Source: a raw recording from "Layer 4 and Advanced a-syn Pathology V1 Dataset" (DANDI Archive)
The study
Alpha-synuclein preformed fibrils, which seed Lewy-like aggregates, were injected into mouse primary visual cortex (V1), and neuronal calcium was then imaged in vivo, in layer 4 at 3-6 months after injection and, in a different mouse line, at a later stage of pathology.

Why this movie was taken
It is one of many raw recordings, not chosen for what it shows. Live Scnn1a-Cre:GCaMP8s mouse 1157, V1, 5 months after injection; the file does not say whether this mouse got fibrils or was a control. Two-photon imaging of GCaMP8s, targeted mainly to layer 4 excitatory neurons; it brightens when they fire and does not label aggregates. The run is labelled DG, read as drifting gratings; stimulus times are not stored. Left: fluorescence, fixed contrast. Right: same field as dF/F above each pixel's 30th percentile, black 0% to white +85%; fine speckle is noise, embossed edges are tissue motion. Imaged at 10 Hz, 4 raw frames averaged per movie frame (0.4 s), 150 frames, 0 to 59.6 s, an excerpt of a longer run. Averaging blurs fast events. Frames were rigidly aligned and smoothed. Spatial scale not recorded; the picture may be rotated or mirrored.

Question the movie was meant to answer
Which cells in this field change their calcium signal during the visual stimulation run, when, and are any changes shared between cells?

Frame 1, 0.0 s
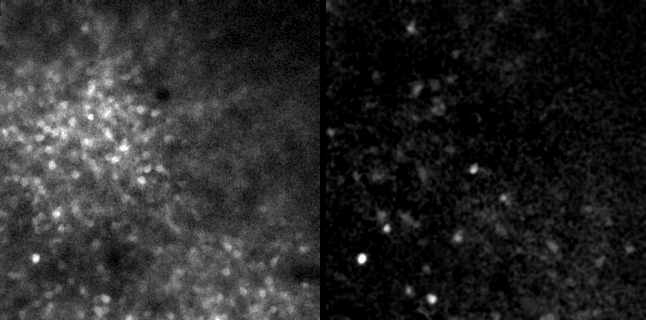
These are probably mostly layer 4 excitatory neurons of mouse visual cortex, the main cortical targets of visual thalamic input. When such a cell fires, calcium enters through voltage-gated channels, GCaMP8s binds it and brightens, and the signal fades as calcium is pumped out. In other V1 recordings, drifting gratings drive cells according to orientation, direction and spatial and temporal frequency, so each grating should recruit only some of them, while running and arousal can shift many together. The run tests whether that recruitment persists in this animal, whose fibril status is unknown; aggregates themselves are invisible here.

The small, crowded somata form one dense group and a second, looser one, with a sparsely labelled stretch alongside that could reflect patchy expression, tissue depth or shading by vessels; the small round dark gap is probably a vessel.

Activity is sparse at this moment. One isolated soma beside a dim patch is strongly above its baseline, another is nearly as high, and a handful are moderately raised, including one at the edge of the dense group. Most of that group is bright in raw fluorescence yet near baseline in dF/F, so its brightness mainly reflects indicator level and resting calcium. The active cells are scattered, which argues against a field-wide event, but one frame cannot tell grating responses from spontaneous firing.

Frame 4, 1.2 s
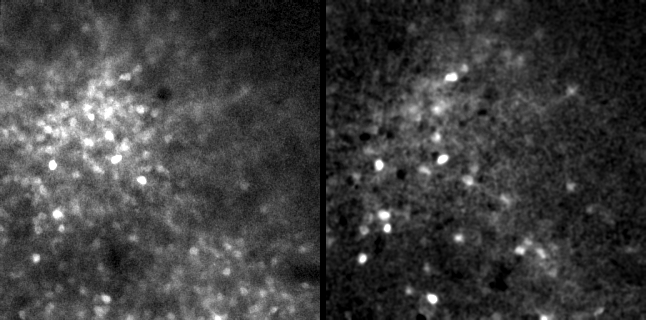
A shared burst of activity starts here. Several neurons fire nearly together, most of them stepping up between 0.8 and 1.2 s: cells at the upper edge, centre and side of the dense group, and one beside an already active cell below it. The central and side ones had begun rising by 0.4-0.8 s. A weaker cluster also rises in the second, looser group.

The whole field brightens by about 13% in the same step, sparse stretch included and roughly in proportion to local brightness, so part of the glow is probably a change in excitation or detection. The upper dense group gains roughly 10% beyond that, probably from calcium in labelled dendrites and axons plus out-of-focus cells. Some somata gain no more than the field-wide step, so recruitment is selective and a simple gain in brightness explains it poorly.

Common thalamic drive at a grating onset would fit, but so would an arousal or running change. The cells active earlier behave independently: the isolated soma declines, another at the edge of the dense group falls back, and one stays high, suggesting continued firing.

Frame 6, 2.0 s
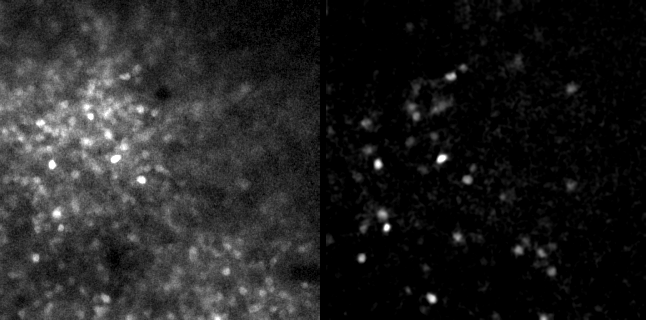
The shared burst is breaking up: the diffuse signal collapses while a subset of neurons stays active. The tissue glow eases by 1.6 s, then falls nearly to baseline across the field by 2.0 s. Cells at the centre and side of the dense group, with two below it, stay strongly raised, so they probably keep firing; slow clearance of earlier calcium could contribute. The upper-edge cell and several others fade, suggesting their drive was briefer.

Recruitment is also staggered. Two neighbours in the upper dense group and one cell in the looser group emerge at 1.6 s and remain visible, and another at the side of the dense group stands out by 2.0 s. Such turnover fits cells with different tuning or latency.

Two things fall together in the lost glow. The sparsely labelled stretch dims roughly in proportion to its brightness, as a drop in excitation or detection would cause and a loss of added stray light would not. The extra glow of the upper dense group, also gone by 2.0 s, remains a good candidate for falling neuropil activity.

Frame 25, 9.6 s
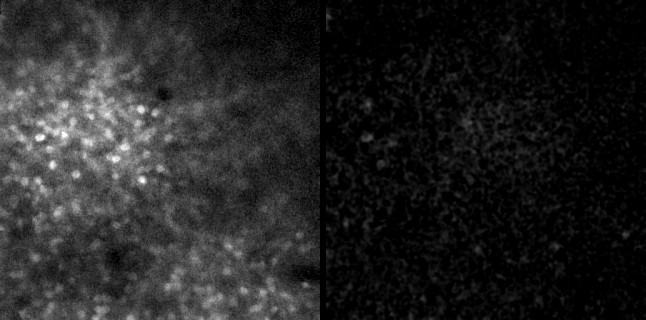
The burst has run down and the field is now mostly quiet. The central cell and the side cell of the dense group decline but stay clearly active at 3.2 s, are faint at 4.4 s and are close to baseline by about 6 s, while the cells below them fade sooner. Their signal halves in roughly a second, whereas GCaMP8s signals in V1 halve in about 0.14 s after a grating ends (PMC10060165), so the slow fades probably reflect tapering spikes rather than clearance alone.

A few cells follow different schedules. One at the far side of the dense group and another below it peak near 4.0-4.4 s. One at the edge of the looser group switches on by 3.6 s and stays raised through 8.4 s. Two neighbours at the side of the dense group rise by 8.4 s and persist weakly at 9.6 s, and an outer-edge cell below them rises from about 6 s, too few to make another shared burst.

Faint field-wide glow returns at 3.2-4.4 and 8.4 s, even over sparse labelling and without broad cell recruitment, favouring a partly non-neuronal background. Sparse firing could mean a blank screen, non-preferred gratings or lower arousal.

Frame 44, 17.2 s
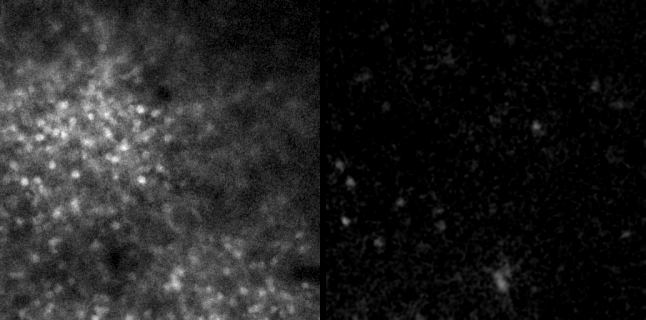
A second shared burst recruits a mostly different set of neurons. The field is almost silent at 10.8 s. By 12.0 s one soma at the upper tip of the dense group and several along its outer side are strongly active, while the central cell that led the first burst is not prominent. This change of members fits a different grating driving differently tuned cells, although spontaneous or arousal-linked firing could also do it.

One of the two neighbours active at 8.4–9.6 s fires again at 12.0–13.6 s after going dark. A few cells in the sparse stretch and the looser group stand out by 13.6 s, when the diffuse glow is strongest. That glow outlasts the peak of the brightest somata and reaches sparse labelling, so its origin stays uncertain.

Most cells then fade, but three on the outer side remain weakly raised at 17.2 s, probably from continued firing. Separately, a small cluster in the looser group has just brightened with a local halo, perhaps adjacent somata and their processes.

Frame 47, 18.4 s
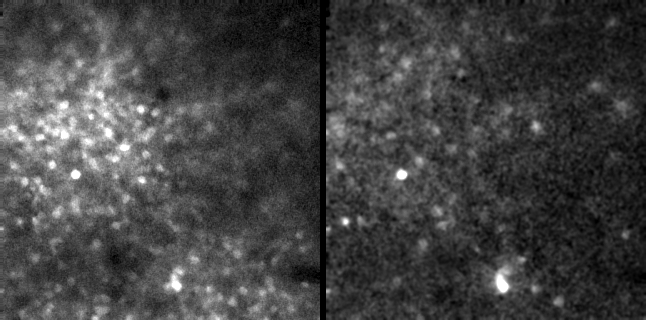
A third shared rise is building, led by a few strongly firing neurons. One soma low in the dense group is near baseline at 17.6 s, clearly active at 18.0 s and far above baseline by 18.4 s, which fits a rapid burst of spikes. The small cluster in the looser group was already raised at 17.2 s and climbs steeply after 18.0 s, mainly in one elongated spot, perhaps two touching somata. Its earlier start suggests that it was not triggered by exactly the same input.

By 18.4 s several dense-group cells rise weakly and the tissue between them glows. Nearly all of that glow is a field-wide brightening shared with the sparse stretch; the dense group gains only a few percent more, so any neuropil contribution is small. Of the outer-side cells left from the second burst, one brightens again while another fades.

A new grating could drive the few strong cells, but slight tissue motion at 18.0-18.4 s leaves room for a movement or arousal effect.

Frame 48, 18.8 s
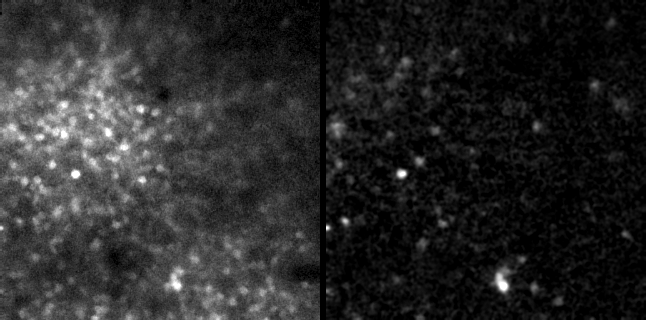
The third shared rise does not develop: the broad glow vanishes within 0.4 s while a few neurons stay active. The low dense-group soma remains far above baseline, and once the field-wide dimming is allowed for it shows no decline, so it is probably still spiking. Its near neighbour, a patch at the outer edge of the dense group and a few faint cells also persist, so some modest co-activation was real. One cell at the extreme edge of the field, visible since 18.0 s, is now strongly bright.

The cluster in the looser group also stays at full strength, and its curved pair of lobes supports adjacent cells or a soma with a process.

The glow falls just as abruptly over sparse labelling, and in proportion to local brightness. A drop this fast and uniform fits a change in excitation or detection better than fading neuropil activity or stray light, although a small neuropil contribution remains possible.

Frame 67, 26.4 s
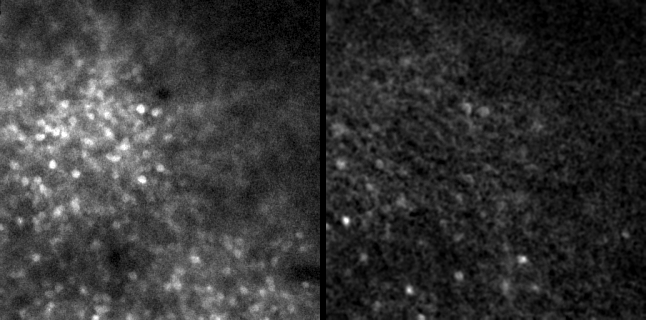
Activity contracts to a few independently firing neurons, then several others become active as this interval ends. The low dense-group soma stays raised through 20.8 s, reaches its strongest signal at 21.2-21.6 s, then declines to a trace at 24.0 s and baseline by about 25.2 s. A plateau with a late peak points to continued spiking for several seconds rather than one burst. The looser-group cluster instead fades from about 19.6 s, with a brief recovery near 20.8 s, and is near baseline by 24.4 s, so the two were active together without sharing a time course.

One cell at the outer edge of the dense group outlasts both. It is strongest at 23.2-24.0 s, dims at 25.2 s and brightens again at 26.4 s, probably through repeated firing. The isolated soma active at the start of the run fires again at 25.2 s and fades after 26.0 s.

By 26.4 s, scattered somata in and near the looser group stand out, possibly sharing a new input. The pair beside the presumed vessel also brightens, less certainly, because the returning field-wide glow carries an embossed texture suggesting tissue motion. Gratings or arousal remain possible drivers.

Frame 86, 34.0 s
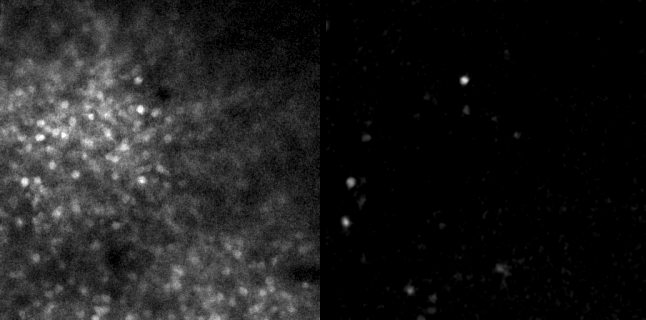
Small sets of neurons take turns here. A cell near the presumed vessel jumps first, at 27.2 s, and is briefly the brightest in the field. By 28.0 s the soma beside the vessel and a neighbour deeper in the dense group step up together, with extra glow in the upper dense group that fits some neuropil activity. The vessel-side soma then holds a high signal until about 31.6 s before weakening, and its neighbour fades more gradually, too slowly for clearance after one brief burst, so their spiking probably tapers. The vessel-side cell was half of the doubtful pair at 26.4 s. Its response now looks real, while its partner drops out.

By 32.4-32.8 s a second set has fired almost together: an outer-side cell, 0.4 s later the cell that had led at 27.2 s, far above its earlier level, and a weaker one above the outer-side cell. Their separation suggests shared input, perhaps a new grating, though chance coincidence is possible with so few cells. All dim by 34.0 s, partly exaggerated by a field-wide background drop.

The outer-edge cell stays raised throughout, implying sustained or repeated firing, whereas the brightest looser-group cell fades gradually and is lost by about 32 s.

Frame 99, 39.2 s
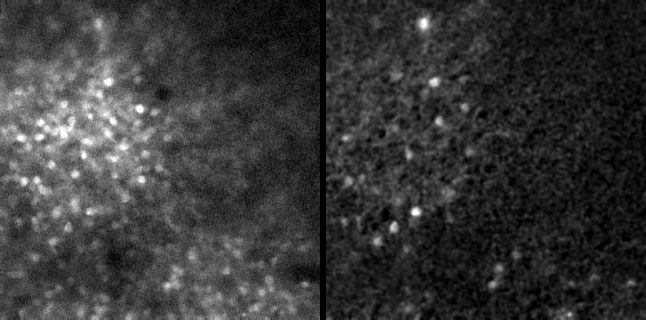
The active population turns over: an outer-side set gives way to neurons spread across the dense group. By 34.8 s several outer-side cells have joined those already active, but they do not peak together. One slightly deeper soma peaks around 36.0-36.4 s, and one member of a close pair catches up with its neighbour by 36.8 s. This staggering suggests shared drive with cell-specific latency or spike rate. Most look faint at 37.6 s because the whole field dims, yet the close pair is still well raised and eases only after 38.4 s. The vessel-side cell, already weak, rises slightly again at 37.2-38.0 s.

A new set begins with a soma at the dense group's lower margin at 37.2 s, a different cell from the low soma active at 18-24 s. By 38.4 s somata at the upper tip and in the upper dense group switch on together. By 39.2 s cells in the centre, beside the lower-margin soma and in the looser group join them. A change of grating would explain this handover. The embossed texture at 39.2 s suggests tissue motion, so movement or arousal may contribute, and the weakest newcomers are uncertain.

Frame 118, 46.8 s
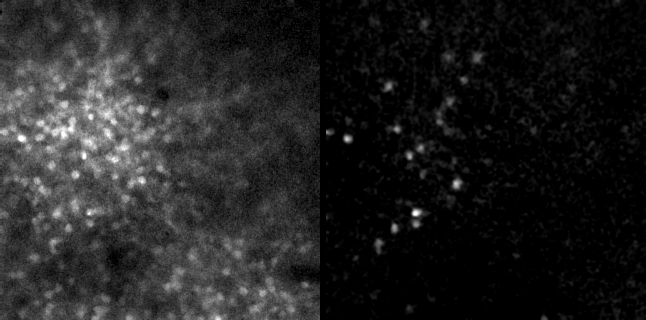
A sustained, mostly dense-group co-activation follows, with many neurons rising and dipping together. The 39.2 s set splits: the upper dense-group cell largely fades by 40.4 s, suggesting brief firing, whereas the upper-tip soma fades with it but fires again at 41.2 s. A central soma and one above it toward the vessel strengthen by 39.6 s and persist, so these weak newcomers were real. At 41.2 s about a dozen neurons step up within 0.4 s, including a cell at the side away from the vessel, the close pair beside it and the lower-margin soma. Tissue movement is also greatest around then, so some of the step may be mechanical or movement-linked.

The set eases at 42.4-42.8 s while a soma below the dense group, active at the start of the run, is briefly the brightest cell; most then recover together at 43.2 s. A cell touching the lower-margin soma joins by 44.4 s and another emerges toward the sparse stretch.

Many of these cells still stand out when the background collapses at 45.6 s, so their activity is not a by-product of that glow. Raised signals lasting over five seconds need continued or repeated spiking, perhaps from a long grating or successive stimuli, though arousal could also sustain it.

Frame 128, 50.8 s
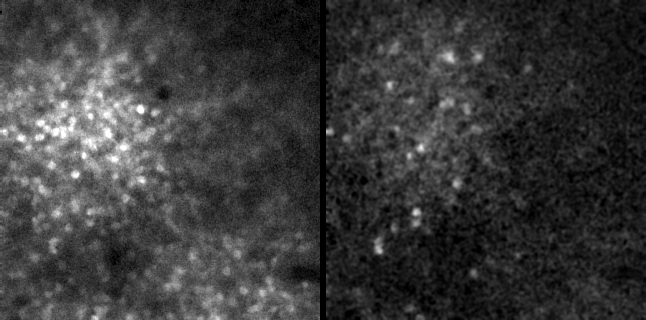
The sustained co-activation gives way to a new mix in which some neurons drop out while others fire again. The side cell weakens and is faint by 50.8 s, and a soma inward of it is lost after 48.0 s, probably as their spiking tapers. The lower-margin soma and its touching partner instead stay active, and the small cluster beyond them dims by 48.0 s then recovers, suggesting renewed firing.

Fresh drive appears between 48.4 and 49.6 s: one upper dense-group cell rises first, and the soma beside the presumed vessel joins at 49.6 s. The upper cell's neighbour and an outer-side cell, both already active around 46 s, strengthen again alongside them. The vessel-side soma also brightens clearly in raw fluorescence, so its response is probably real, although the dark spot beside it indicates some tissue shift.

The glow at 49.6-50.0 s is concentrated in the dense group and spares the sparse stretch, making neuropil activity more plausible than in earlier flashes. By 50.8 s it spreads field-wide, so background change contributes again. A new grating or arousal could explain the regrouping.

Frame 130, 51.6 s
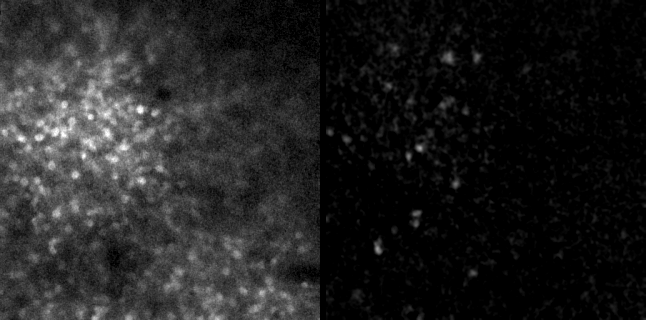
The same neurons remain active while the shared component falls away, and no clear new set is recruited. The central soma with its smaller neighbour, the two upper dense-group cells, the low soma with its touching partner and the small cluster beyond them all stay above baseline at 51.6 s. They dim together with the background, so much of their apparent loss is not a drop in spiking.

Some cells lose more: the vessel-side soma, the close pair near it and the outer-side cell still stand out at 51.2 s but are faint by 51.6 s, suggesting that their firing is easing first.

The glow clears from the sparse stretch by 51.2 s yet lingers weakly in the dense group, partly as a band between the central soma and the close pair, before fading. That fits a modest signal from neuropil or out-of-focus cells on top of a field-wide background change. A grating ending or arousal falling could explain the easing.

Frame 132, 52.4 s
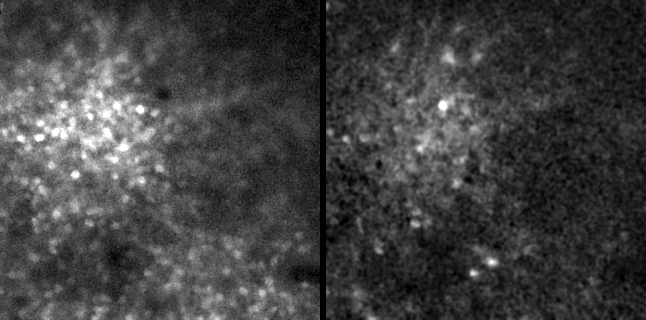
A new, very selective recruitment begins as the earlier activity lingers. One soma, apparently a member of the close pair near the presumed vessel, is barely above baseline at 52.0 s and then jumps to the brightest signal in the field by 52.4 s, also visible in raw fluorescence. Such a step fits a fresh burst of spikes, so the fading noted at 51.6 s was a pause for this cell. In the looser group, one soma that was already faintly active strengthens just as a neighbour switches on, suggesting shared input, perhaps a new grating.

The two upper dense-group cells and the low soma stay active, while the small cluster beyond weakens further.

The glow at 52.4 s is strongest in the dense group, as expected from neuropil activity, but new dark spots where somata dim point to tissue movement. Weak, broad brightening there is therefore uncertain, and movement-linked arousal is an alternative driver.

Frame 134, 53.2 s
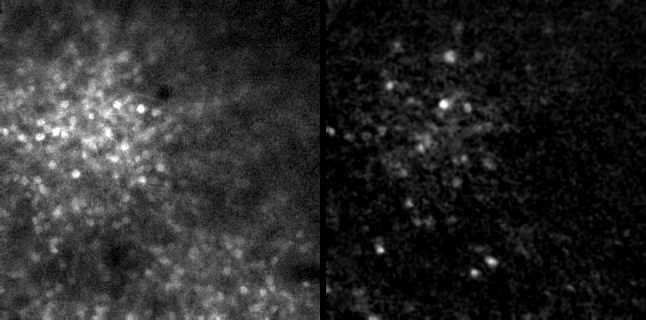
The selective recruitment widens through neurons that had been active before, even as the field-wide brightening falls away. The cell that jumped at 52.4 s is still the brightest in the field, and its signal has not declined, so it is probably still spiking. Between it and the presumed vessel, another soma, probably the vessel-side cell seen earlier, emerges by 52.8 s and remains, suggesting renewed firing after its fade at 51.6 s.

Other earlier responders fire again in sequence: the cell on the outer upper side of the dense group strengthens at 52.8 s and sharpens by 53.2 s, while one member of the small cluster beyond the lower-margin soma recovers only at 53.2 s. Since they gain while the background falls, their rise is not borrowed glow. The looser-group pair stays active together, and only one of the two upper dense-group cells holds its signal.

Most of the lost brightening was shared with the sparse stretch and is therefore probably non-neuronal. The dense-group tissue stays a few percent brighter than the sparse stretch, so some neuropil activity may continue. Staggered grating responses would fit, as would lingering arousal.

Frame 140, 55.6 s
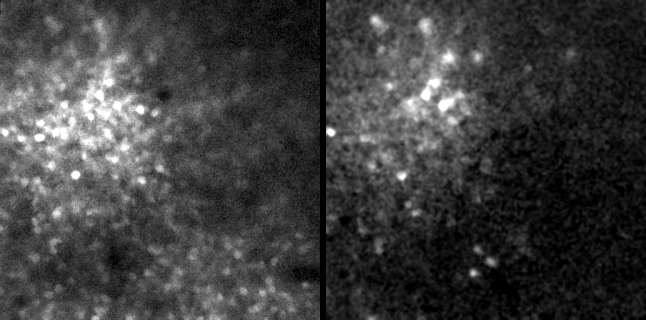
A new shared burst, strongest in the upper dense group, follows a short lull. Until 54.8 s only a few neurons hold on: the cell that jumped at 52.4 s slowly dims, the vessel-side soma drops out and the small-cluster cell fades, as expected if spiking tapers, while a cell at the field edge has been climbing since 53.2 s.

At 55.2 s two adjacent somata above the jumping cell switch on together and strengthen by 55.6 s, also in raw fluorescence. Neither is new: the lower one fired with the vessel-side soma at 28.0 s, and the upper one with the upper-tip cell at 38.4 s. That upper-tip cell joins again now, so part of an earlier grouping recurs. The jumping cell rebounds beside its brightening partner, the field-edge cell reaches its strongest level, and the low dense-group soma that fired at 18-24 s follows. A second upper-margin soma is strong by 55.6 s. The looser-group pair carries on, with a third neighbour strengthening.

The glow concentrates around the new responders, about 20% above the sparse stretch, and includes a thin streak toward the upper margin, perhaps a dendrite or axon bundle, so neuropil activity probably contributes. This regional clustering fits shared input, such as a new grating, though arousal remains possible.

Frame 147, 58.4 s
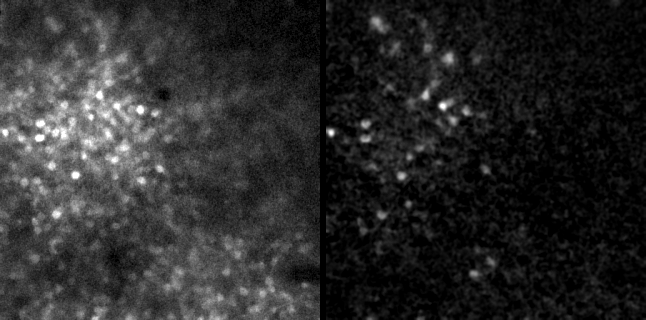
The shared burst breaks into unequal tails, and a few more neurons join before it is over. The regional glow loses over a third of its strength by 56.0 s and most of it by 56.4 s, but many somata outlast it, so their responses were real. The two adjacent somata that switched on at 55.2 s ease by 56.8 s; the lower one then rebounds at 57.2 and 58.0 s while the upper one stays weak, suggesting repeated against briefer firing. The low dense-group soma peaks at 56.0 s and slowly declines, whereas the field-edge cell and the cell that jumped at 52.4 s remain strong, implying continued spiking. One upper-margin soma peaks only at 57.2 s. In the looser group the late third neighbour weakens as the pair dims.

A cell toward the sparse stretch emerges by 56.4 s and persists. The vessel-side soma returns by 58.0 s, and two neighbours on the outer side, one of them weakly active since 55.6 s, stand out together by 58.4 s, after the background fell. A brief glow at 58.0 s stays within the upper dense group, consistent with neuropil activity, though its rapid loss leaves axial movement possible. Overlapping grating responses would fit this handover, as would waning arousal.

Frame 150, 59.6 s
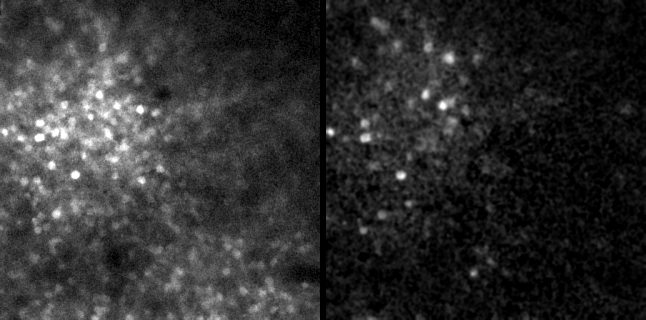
The burst's tail narrows to fewer neurons by 59.2 s, then several of them fire again. The low dense-group soma, declining since 56.0 s, is dimmest at 58.8 s, then climbs through 59.2 and 59.6 s. It keeps gaining as the background falls, so a renewed bout of spiking is likely. The cell that jumped at 52.4 s, the lower of the two somata above it and the field-edge cell stay strong and also gain modestly at 59.6 s, implying continued firing with some shared modulation.

Others drop out: the vessel-side soma and the cell toward the sparse stretch are nearly lost by 59.2 s despite a rising background, probably as spiking stops, though tissue movement could contribute. The two outer-side neighbours dip at 59.2 s and recover at 59.6 s together, the lower one more strongly, so their firing still looks linked. One looser-group cell outlasts its partner.

The 59.2 s glow is field-wide and streaky, favouring movement. By 59.6 s it has cleared from the sparse stretch but lingers in the dense group, leaving room for some neuropil activity. Without stimulus times, gratings and arousal remain unseparated.

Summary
Layer 4 excitatory neurons, probably the main labelled cells, receive visual thalamic input. Firing admits calcium, which brightens GCaMP8s until it is cleared. Activity here was sparse and changeable. Scattered cells were active at 0 s, then a shared burst at 0.8–1.6 s broke into cell-specific tails and ran down by about 6 s. A mostly different set fired around 12.0–13.6 s. At 18.0–18.4 s a few neurons fired strongly, but the accompanying broad glow vanished within 0.4 s.

Small sets then took turns: cells near the vessel from 27.2–28.0 s, outer-side cells at 32.4–36.8 s, and dense-group cells from 38.4 s. About a dozen dense-group cells stepped up together at 41.2 s and many stayed active to about 46.8 s. Activity regrouped at 48.4–49.6 s, followed by a selective jump at 52.4 s and a shared burst at 55.2–55.6 s. Several neurons were still active at 59.6 s. Responses lasting several seconds probably reflect continued or repeated spiking, because GCaMP8s signals in V1 usually halve in about 0.14 s after a grating ends (PMC10060165).

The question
The movie answers this partly. It clearly shows individual neurons changing: the low dense-group soma from 18.0 to about 24 s and again from 55.2 s; the vessel-side soma from 28.0 s; and the cell that jumps at 52.4 s and remains strong at 59.6 s. Some changes are shared. Joint onsets at 1.2, 39.2–39.6, 41.2, 43.2 and 55.2 s involve more cells than chance alignment would give, although tissue movement near 39.6–41.2 s weakens that case. The first burst's set does not return as a group, whereas neighbouring later events share members, and the outer-side set of 12 s partly recurs near 33 s. The field-wide glow is weak evidence of sharing: it scales with tissue brightness even over sparse labelling, and similar fluctuations occur in two other recordings of the dataset, so much of it is probably optical. Without stimulus times, repeats or running records, the movie cannot assign these events to gratings, and it says nothing about fibril effects.

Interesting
1. Late activity favours the dense group: the number of active somata there rises about fourfold from the first ten seconds to the last, while cells elsewhere show no such rise. This could mean rising arousal or a change in stimuli. Slow axial drift is less likely, because the fine structure of quiet tissue stays nearly constant. The shift is clear, its cause unknown. Pupil, running and stimulus records, plus a calcium-independent reference channel, would separate these.

2. Groupings are flexible. The two adjacent somata that switch on together at 55.2 s had fired with different partners earlier, the lower with the vessel-side soma at 28.0 s and the upper with the upper-tip cell at 38.4 s. Overlapping tuning could explain this, as could arousal; signal spilling between neighbours may exaggerate the joint onset. I am moderately confident in the joint onsets, less so in shared input. Higher-resolution imaging with neuropil subtraction and repeated gratings would test it.

3. Several neurons stay raised far longer than indicator clearance: the outer-edge cell from about 10 to 39 s, the lower-margin soma for most of 37–53 s. This could reflect sustained drive, recurrent excitation or altered excitability; altered calcium clearance is also possible. Fibril-seeded mice showed stronger somatosensory cortical responses to whisking in other work (PMC8643497), but long bouts also occur in two other recordings here whose fibril status is equally unknown. The time courses are fairly secure, the mechanism speculative. Simultaneous cell-attached recording and comparison with identified controls would help.

